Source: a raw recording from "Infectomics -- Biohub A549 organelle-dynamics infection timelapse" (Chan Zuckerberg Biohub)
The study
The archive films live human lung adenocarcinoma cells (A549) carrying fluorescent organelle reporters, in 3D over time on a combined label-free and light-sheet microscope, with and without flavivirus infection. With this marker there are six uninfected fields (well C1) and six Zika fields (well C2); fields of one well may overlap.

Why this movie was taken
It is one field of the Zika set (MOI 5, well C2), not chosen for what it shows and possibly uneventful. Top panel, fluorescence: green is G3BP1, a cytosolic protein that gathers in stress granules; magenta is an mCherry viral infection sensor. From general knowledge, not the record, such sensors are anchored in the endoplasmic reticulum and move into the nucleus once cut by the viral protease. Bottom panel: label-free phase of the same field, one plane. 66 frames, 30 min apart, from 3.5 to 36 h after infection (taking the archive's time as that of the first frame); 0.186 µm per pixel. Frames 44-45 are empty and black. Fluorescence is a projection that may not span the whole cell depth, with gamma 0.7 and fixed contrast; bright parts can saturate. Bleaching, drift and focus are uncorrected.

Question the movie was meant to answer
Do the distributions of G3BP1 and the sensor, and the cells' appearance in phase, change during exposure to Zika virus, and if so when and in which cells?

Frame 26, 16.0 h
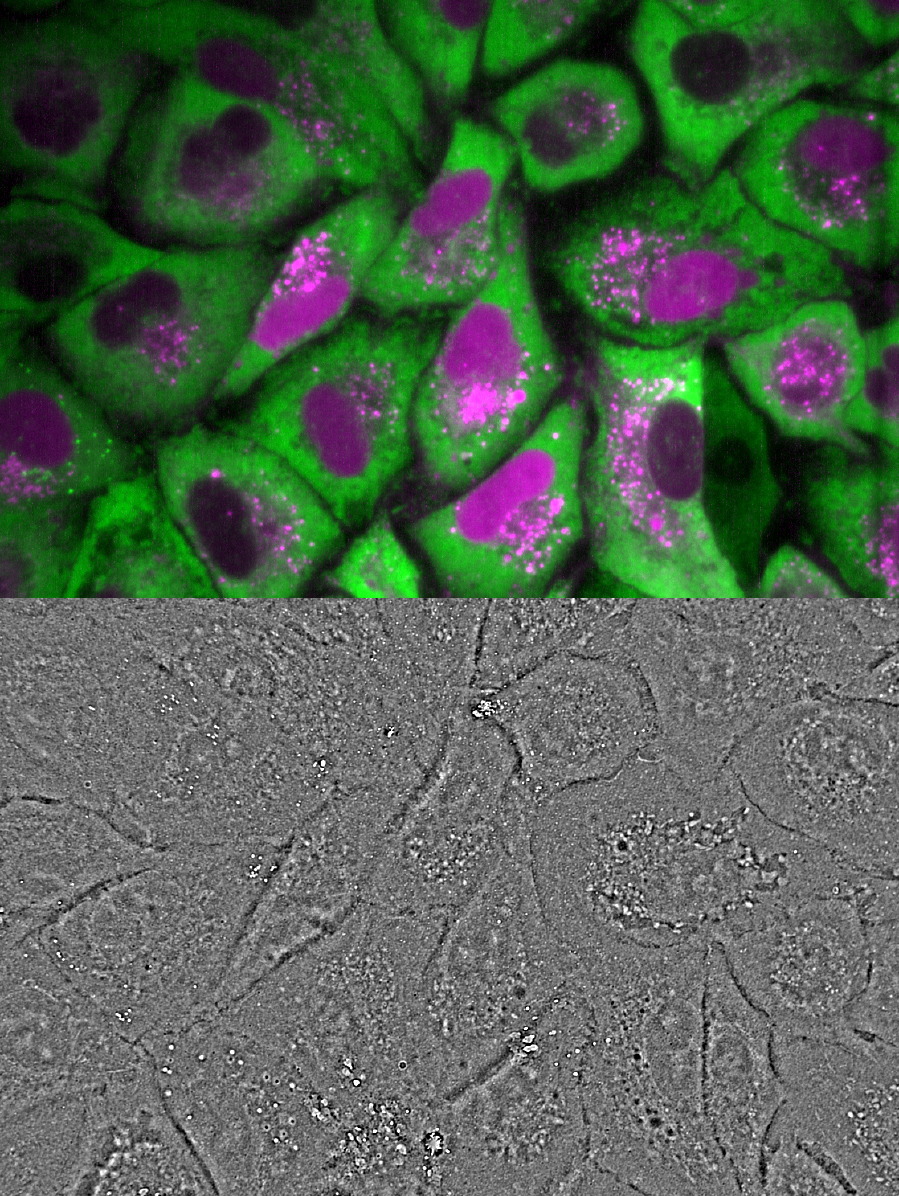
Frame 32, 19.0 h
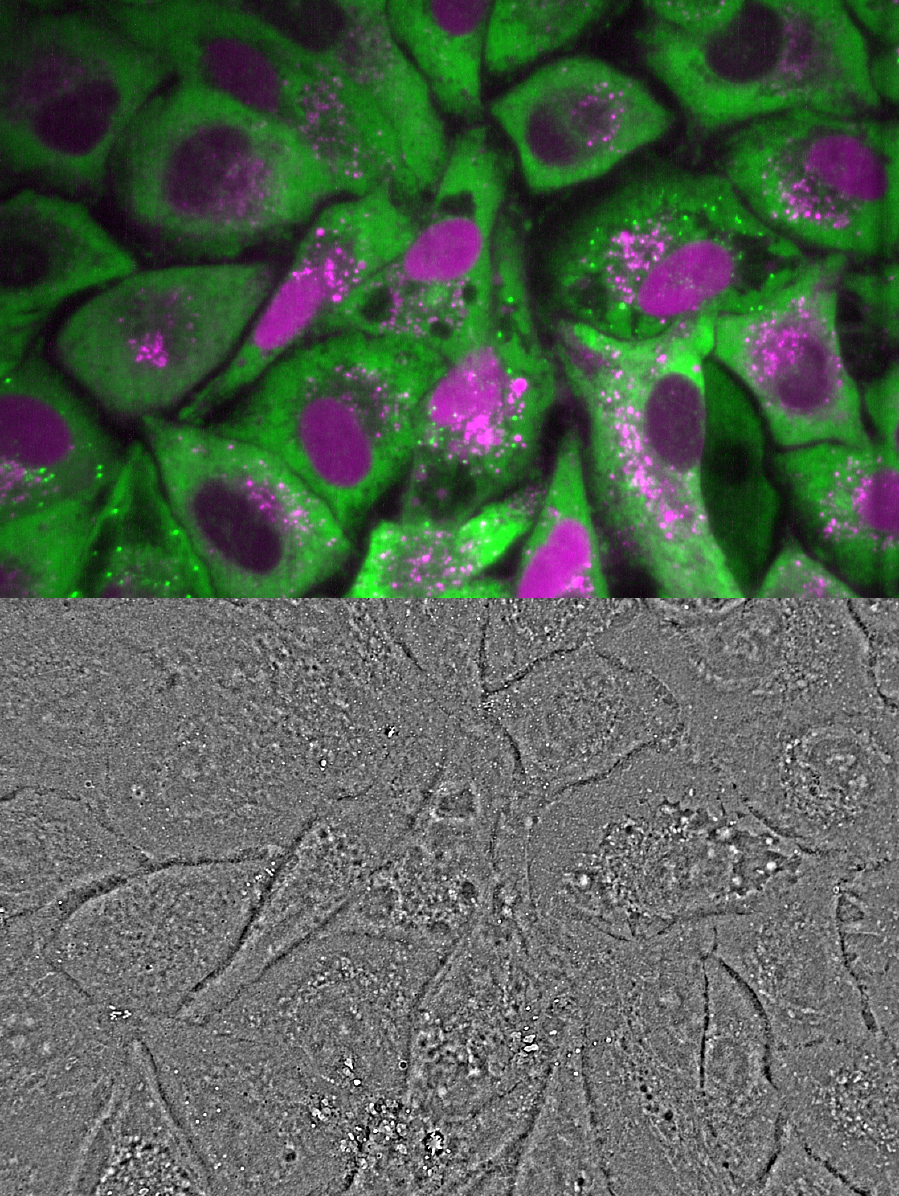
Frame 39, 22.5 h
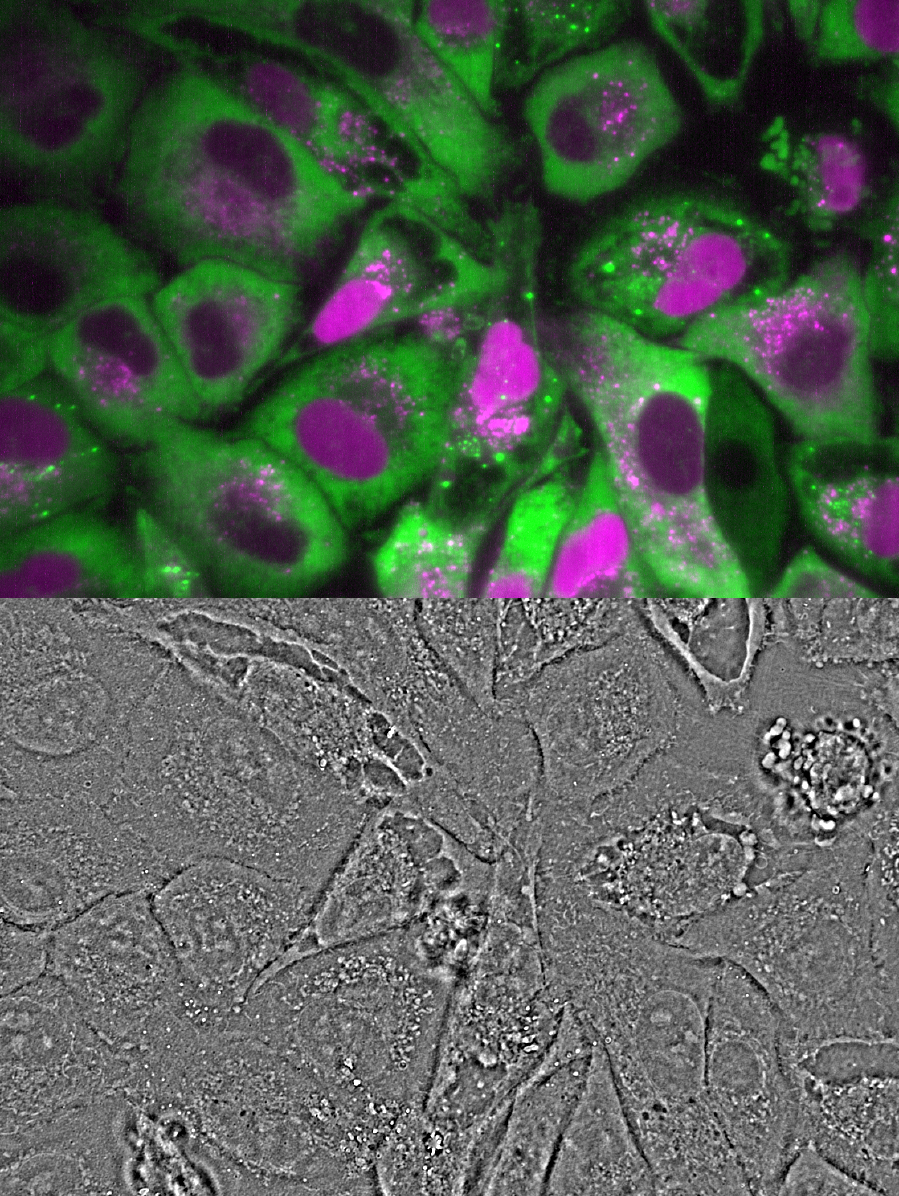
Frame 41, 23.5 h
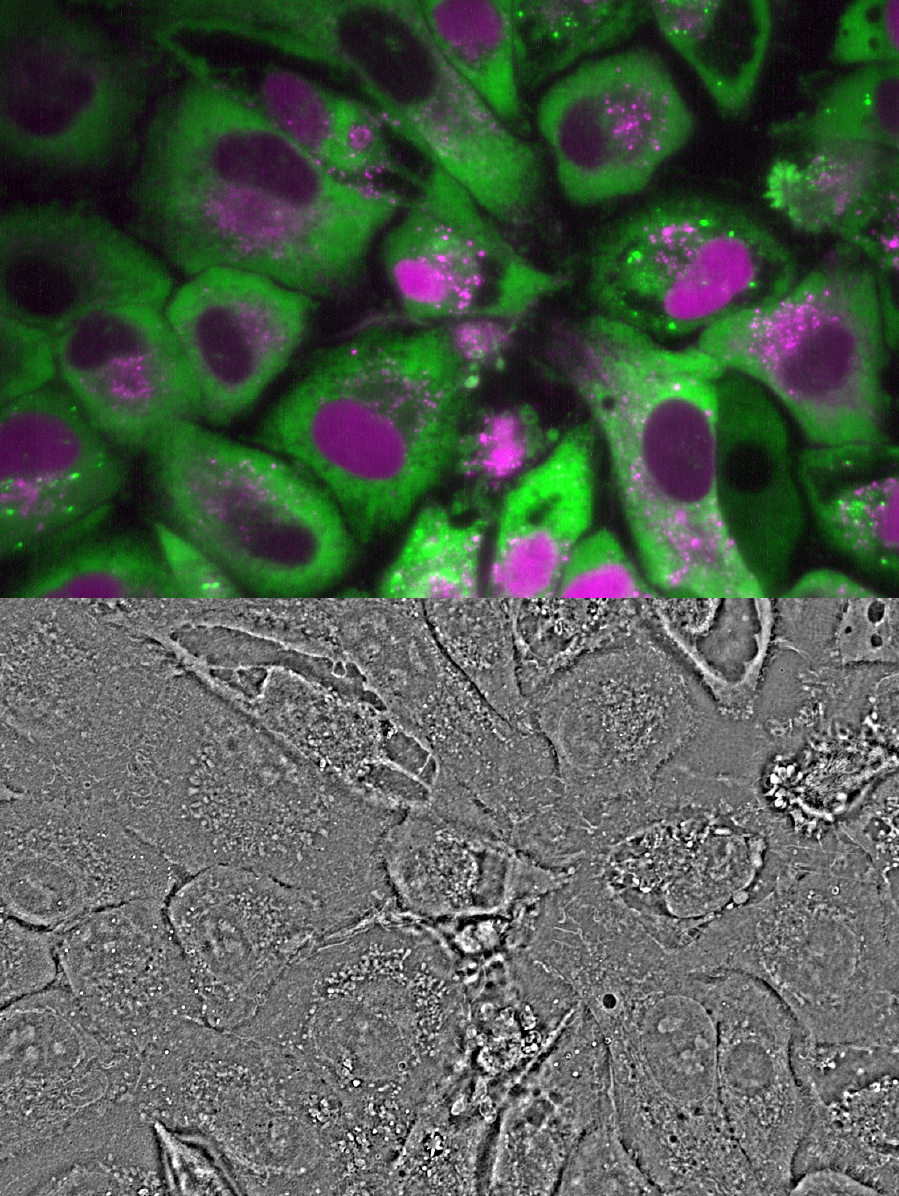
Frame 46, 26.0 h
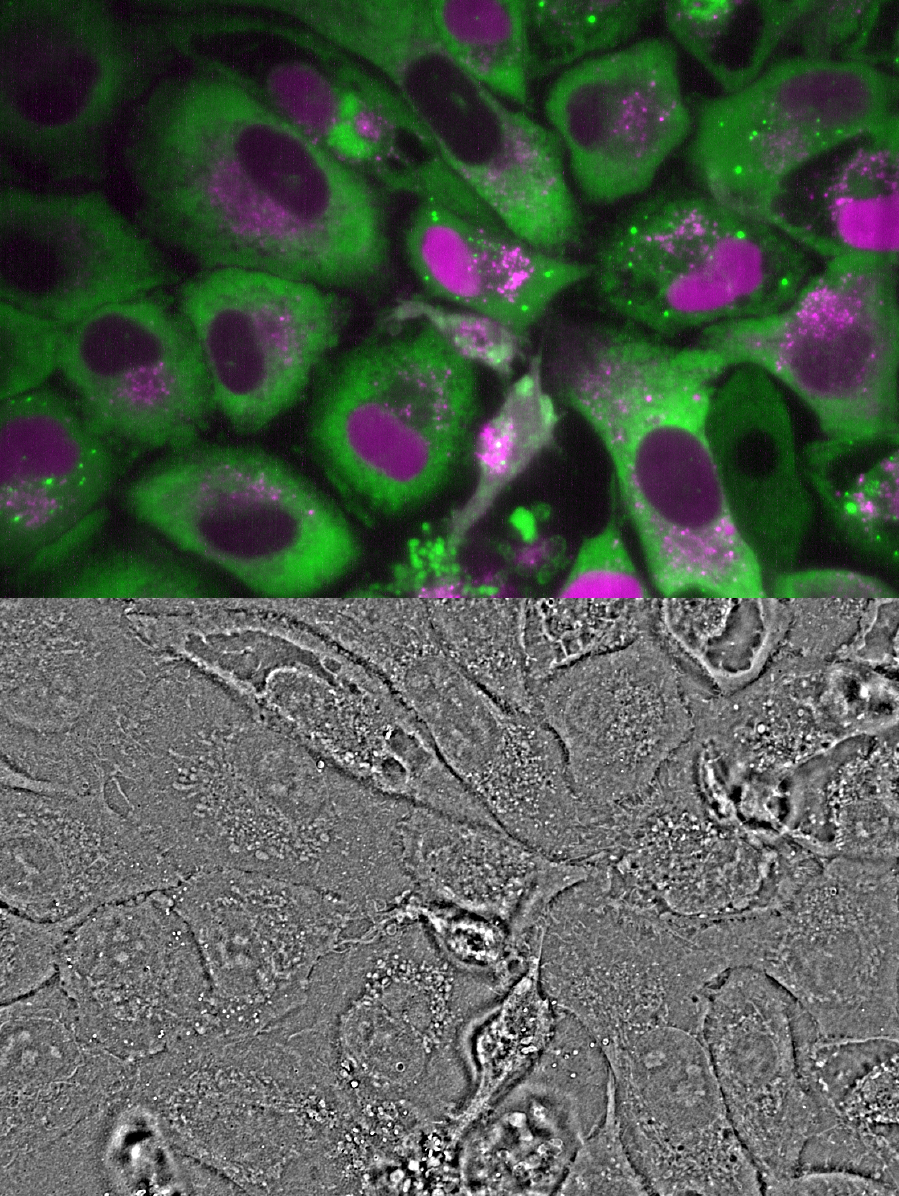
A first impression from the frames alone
A recurring order: nuclear sensor, then G3BP1-free compartments, then their shrinkage near the time foci appear. Frames: in the large cell compartments open at 16.5 h and shrink as many foci appear at 18.5-19 h. The central cell opens compartments by 17 h; some have shrunk by 19-20 h, and foci become prominent by 21-23 h. The spindle cell's compartments vanish by 24 h and small foci are present by 26 h. Inference: resolving a vacuole may itself trigger translational arrest, by returning fluid, ions or calcium to the cytosol or by ER stress signalling through PERK, instead of both being parallel damage. The order is not universal, because the left-edge cell has foci without obvious compartments.

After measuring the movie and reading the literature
Bubble-like compartments often precede stress-granule-like dots in Zika-exposed cells
In 13 of 23 Zika-exposed lung cells scored by eye, G3BP1-free compartments were visible before sharp G3BP1 dots appeared, but the other 10 showed no obvious large compartment first and 4 of the 13 formed dots while theirs stayed open or grew, so compartment collapse is not required for the dots.

The causal idea fails first. Resolving a compartment is not required for G3BP1 foci: of 23 Zika-exposed cells with an abrupt foci onset, scored by eye and unblinded, 10 had no obvious large compartment beforehand (3 of them doubtful), and 4 of the 13 that did had it open or growing at onset. No mechanism can be tested here, and a lag cross-correlation was not run because only three area traces are usable.

What is seen is an order in the 13. In the large cell the sensor is nuclear at 15 h. G3BP1-free spaces open at 16.5 h, reach 147 square micrometres at 17 h and fall to 94 by 18.5 h; at 19 h foci strength rises from 71 to 259 in one frame. Phase outlines the same spaces. Foci appear in the central cell at 18.5 h and in the daughter at 19.5 h, where one compartment is still open and the measured area does not shrink. In the spindle cell the spaces close before foci, which appear across the black frames.

The order recurs in 4 of 4 other Zika fields, weakly in two, and no foci onset was found in the one uninfected field. All Zika fields share one well. A field_C_2_001000 cell loses area as foci start at frames 38-39. Against that, a field_C_2_002001 cell gains foci at frame 32 while its area grows from 8 to 58 square micrometres by frame 40. A few foci-forming cells show no evident nuclear sensor, so the full sensor-first order is not general.

I favour partly separate late responses, at about even odds. In Zika-infected A549, eIF2-alpha phosphorylation was mainly PKR-dependent with PERK minor, though translation arrest was seen only with dengue. A shared upset remains a serious rival: cytosolic sensor rose around opening and fell back by or soon after foci in 4 of 5 measured vacuolated cells. The fifth did not fit, a cell without visible compartments behaved similarly, and fixed masks and a missing control limit this.

The projection may not span the cell, so apparent shrinkage could be movement out of range; one-frame foci onset in single cells beside unchanged neighbours is harder to explain that way.

The nearest opened paper reports granules in a minority of fixed Zika-infected cells, and another reports vacuolization. The live order in 13 of 23 cells is what remains new after a limited search; that the foci are stress granules and the spaces are ER is inference.

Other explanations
1. One shared volume, ion or permeability upset causes opening, partial recovery and foci: about 30% (raised). FOR: cytosolic sensor rises around opening and is lower by or soon after foci in 4 of 5 measured vacuolated cells: large 79 (frame 24) -> 194 (28) -> 118 (32); central 222 (27) -> 297 (29) -> 161 (31); daughter 95 (24) -> 198 (29) -> 84 (33); _001000 cell 145 (32) -> 282 (35) -> 148 (40). Cytosolic G3BP1 falls around opening in these four, and rises again by foci onset in three, not in _001000. AGAINST: the fifth (_002001 frame 32) peaks one frame after onset (171 at frame 30, 285 at 33) and has no matching G3BP1 fall; the upper-right main cell shows a rise and fall (71 -> 148 -> 89, frames 28-34) without a visible large compartment; fixed ellipses and a green-based mask could create part of it; no control trace was made.
2. Shrinkage triggers arrest: about 6%. FOR: 9 of 13; in _001000 area falls 108 -> 54 um2 as foci begin at frame 38; in _002001 frame 49 a compartment vanishes as foci appear. AGAINST: 4 of 13 and the 10 cells without; _002001 area grew 8 -> 28 -> 58 um2 over frames 31, 33, 40 with foci from 32; compartments reopen in the frame-49 cell by frame 55; in the large cell shrinkage leads foci by 1.5-2 h.
3. PERK signalling from ER dilation: about 6%. FOR: order in 13 of 23. AGAINST: the 10 cells; minor PERK role in PMC10653888.
4. Focus, projection or movement artefact: about 5% for order and foci. The projection may not span the cell, so a compartment or spot could move in or out of range; apparent SHRINKAGE cannot be cleared of this. Opening is less doubtful because phase outlines it, though in one plane. Neighbouring cells do not change in step.
5. Field-wide medium event: about 3%; onsets spread over frames 25-64.

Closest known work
NEAREST OPENED: PMC6613768 (passages): Huh7, MOI 5, 24 h, fixed; about 10% of Zika-infected cells hold TIA-1 granules and 1-25% across markers including G3BP1. Same: G3BP1-type granules in a minority of infected cells. Different: no live timing or vacuole order in passages read.
PMC7508361 (passages): Zika-infected human myoblasts, strong vacuolization and less dense ER lumen in EM at 48 h. Same: vacuoles. Different: no G3BP1 timing in passages read.
PMC10653888 (passages): Zika in A549, eIF2-alpha phosphorylation peaks at 24 h, mainly PKR, PERK minor; translation arrest only with DENV4; no vacuoles or live foci in passages read.
PMC5470047 (Monel 2017, Zika vacuolization and paraptosis-like death): tried, not in the open collection; known only as cited in PMC7508361.
PMC9388085: search abstract only.
LEFT AS NEW: the live, single-cell order of compartments and abrupt foci, in 13 of 23 cells of one well; not found in a limited search.

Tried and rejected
Whole-field foci counts with two local-contrast detectors: rejected, overlays showed they fired on cell edges and noise. Spot counts without a strong contrast threshold: noise-dominated, replaced by top-ten contrast. Area for central, daughter, spindle and control cells: contaminated by edges or movement (control readings 9-200 um2 with no visible compartment). Lag cross-correlation: not run, too few usable traces. Cytosolic traces were not run in controls, so the shared-upset idea lacks its negative control. Searches for a vacuole-to-granule order found none.

